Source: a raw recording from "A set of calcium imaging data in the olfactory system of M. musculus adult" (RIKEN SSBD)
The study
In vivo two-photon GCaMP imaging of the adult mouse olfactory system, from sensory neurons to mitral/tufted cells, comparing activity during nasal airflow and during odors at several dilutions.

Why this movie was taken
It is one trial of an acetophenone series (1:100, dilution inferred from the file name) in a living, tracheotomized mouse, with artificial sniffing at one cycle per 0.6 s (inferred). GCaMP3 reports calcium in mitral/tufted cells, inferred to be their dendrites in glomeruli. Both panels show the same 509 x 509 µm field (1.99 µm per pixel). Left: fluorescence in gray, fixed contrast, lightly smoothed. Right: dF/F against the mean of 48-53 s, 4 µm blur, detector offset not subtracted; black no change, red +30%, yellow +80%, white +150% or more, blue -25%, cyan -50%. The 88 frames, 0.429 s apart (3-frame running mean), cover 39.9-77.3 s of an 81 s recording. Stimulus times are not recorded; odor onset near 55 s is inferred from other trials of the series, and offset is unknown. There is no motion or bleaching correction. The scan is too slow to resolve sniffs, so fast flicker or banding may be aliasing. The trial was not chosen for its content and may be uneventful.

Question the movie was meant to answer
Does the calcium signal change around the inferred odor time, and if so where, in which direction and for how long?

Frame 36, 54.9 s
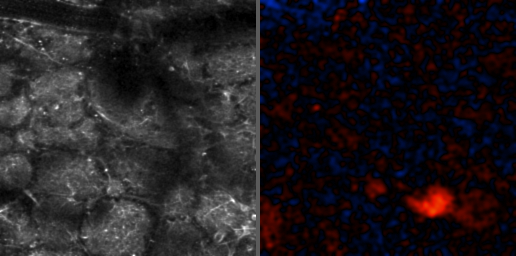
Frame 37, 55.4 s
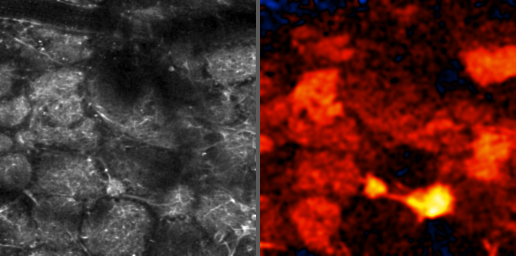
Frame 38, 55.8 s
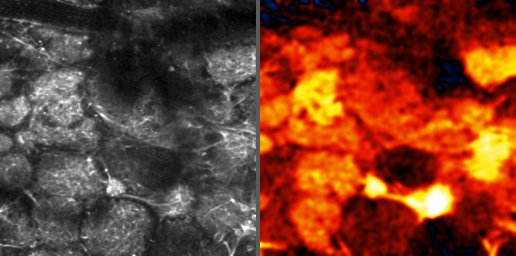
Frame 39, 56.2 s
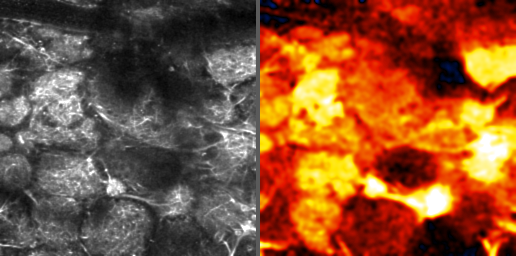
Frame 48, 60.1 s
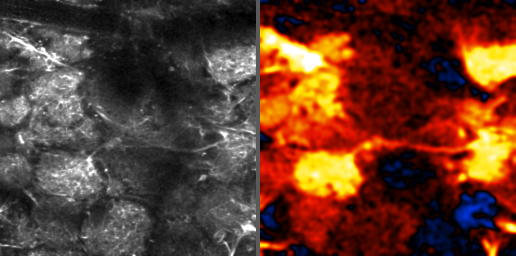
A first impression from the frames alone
The first responder collapses during odor and does not re-fire when the odor falls, which weakens simple overdrive. Seen: this glomerulus switches on first, passes the display ceiling and is near baseline by about 59.7 s while its neighbours stay strongly active. At the shared fall from 67.4 s it shows no renewed rise and stays about 6% low at the end. Inference: if depolarization block of very sensitive sensory neurons had silenced it, falling acetophenone should pass back through its working range and re-excite it, as may happen in the small right-hand tuft. The missing return favours lasting receptor or transduction desensitization, or strong presynaptic or local inhibition that outlives the odor. The notes discuss the collapse but not this missing return. Slow recovery from block, or very fast odor clearance, could still hide it.

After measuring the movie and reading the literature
An early-firing glomerulus quits early, stays silent
In the mouse smell centre, one glomerulus that answers strong acetophenone early is back near or below its resting level within about five seconds while neighbours stay active, and in three of three trials it does not visibly fire again when they switch off, which fits ordinary adaptation or inhibition and does not identify the cause.

What could not be tested comes first. No lower dose, sensory axon recording, glutamate signal or inhibition block was available, so the cause of the silence is unknown. The claim that this glomerulus fires first in the field also came out weaker than stated: after allowing for the time the laser takes to scan down the frame, it is first in one of three trials, tied in one and slightly late in one. It does lead the left and lower-left glomeruli in all three.

The rest of the observation holds. Each glomerulus gathers input from sensory neurons with one odorant receptor. Strong acetophenone activates many. This one, joined by a thin process to a bright round partner, rises to +238% at 56.2 s and is at +7% by 59.7 s, while neighbours still sit near +100% at 63 s. Its collapse is about as fast as the neighbours' fall when the stimulus seems to end, so drive appears to stop within one or two seconds. When the neighbours switch off at 67-68 s, it shows no rise. Both other trials of the same field and dose repeat the collapse and the missing return, making three of three.

Several limits matter. The movie is a three-frame running mean, which blurs timing, and it ends at 77.3 s. Artificial rebounds with the same averaging would have been seen at 3-5% of the onset in two trials, and 10-15% in the third. Offset rises are found elsewhere in the field, so the method works. The glomerulus steps down at offset; light lost from neighbours explains part of this, but less than half in the main trial once a suppressed neighbour is left out of the comparison.

The missing return counts against a simple, quickly reversible overdrive. It does not exclude it: odor may clear in less than one sniff, and block may recover slowly. The right-hand tuft is a poor comparison, being late and then active for about eight seconds after offset. Response size does not predict collapse: a weakly responding glomerulus also collapses, and a strongly responding one persists.

I lean towards fast adaptation on the input side, because mitral/tufted dynamics are known to mirror glutamate input and habituation after long odor is peripheral. Inhibition is a close rival: two of three trials dip below baseline during odor, and circuit blockade can reduce adaptation. Dendritic calcium cannot decide.

The source paper could not be read. Transient responses to odor are known. What is left is a bounded missing return in one glomerulus and its partner.

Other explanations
1. Local or lateral inhibition outliving the odor (about 30%). For: below-baseline dips in 2 of 3 trials; a residual downward step at offset; bulb blockade can reduce adaptation of glutamate input (PMC8578712); inhibition can limit sensitive glomeruli (PMC11908152). Against: inhibition driven by the neighbours should relax as they fall from 67 s, yet it stays low to 77 s; a check found mitral/tufted suppression nearly always accompanied by reduced glutamate.

2. Depolarization block with slow recovery, or odor cleared too fast to show a return (about 18%). For: neighbours fall with 0.5-1.0 s constants, near indicator decay, so passage through the working range may last under one 0.6 s sniff. Against: a single brief pulse of 3-5% of the onset would have been detected in two trials; response size does not predict collapse, since the mid glomerulus collapses from a peak of only 81-87% while the right-hand neighbour, at 199-212%, persists.

3. Artefact as the cause of collapse or missing return (under 2%). Clipping, drift and duplicates are excluded and neighbours stay bright. Artefact does matter for the onset order (scan timing) and for part of the offset step (neighbour light).

The right-hand tuft is not a test of re-excitation. It responds late in 3 of 3 trials, and its offset rise lasts about 8 s, which equally fits release from inhibition.

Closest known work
PMC8059884 (opened), nearest. Same: mouse mitral/tufted glomeruli; transient-at-onset, adapting, suppressive and biphasic responses, with input and output measured together. Left as new here: a bounded absence of an offset return in one glomerulus and its partner, 3 of 3 trials. The passages read do not test this.

PMC4585128 (opened). Habituation after 30 s of odor is peripheral. Differs: later test pulses, wide-field imaging.

PMC11908152 (opened). Mitral/tufted glomeruli, acetophenone among the odors; sensitive glomeruli respond less at high dose. Differs: the authors say this is not rapid adaptation.

PMC8578712 (opened). Blocking glutamate receptors reduced adaptation of glutamate input; mitral/tufted suppression persisted under GABA-B block.

Lecoq et al. 2009, PMC6666444 (not in the open collection). Known only through citations in checks: fast, peripherally mediated adaptation at high odor concentration, in rats. Possibly the closest in substance.

PMC6397952 (abstract only). Some mitral/tufted cells respond to concentration decrements; a lead for offset rises.

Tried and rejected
- Clipping, drift and duplicated frames: rejected.
- Scan order: not rejected. It removes the field-wide lead in 2 of 3 trials.
- The 3-frame mean: it blurs onset order and weakens a one-sniff event. Simulated pulses carrying the same mean were still detectable at the stated limits.
- Excerpting: the movie stops at 77.3 of 81 s, so a later return is untested.
- Offset step as pure neighbour light: rejected as a full account.
- Hidden rebound: none above the stated limits.
- Pixel correlations of latency with persistence: withdrawn, as they were not corrected for scan time.
- "6% low at the end": not reproduced.
- The partner was not identified: about 40 µm across, seemingly too large for one tufted cell body, joined by a thin process.

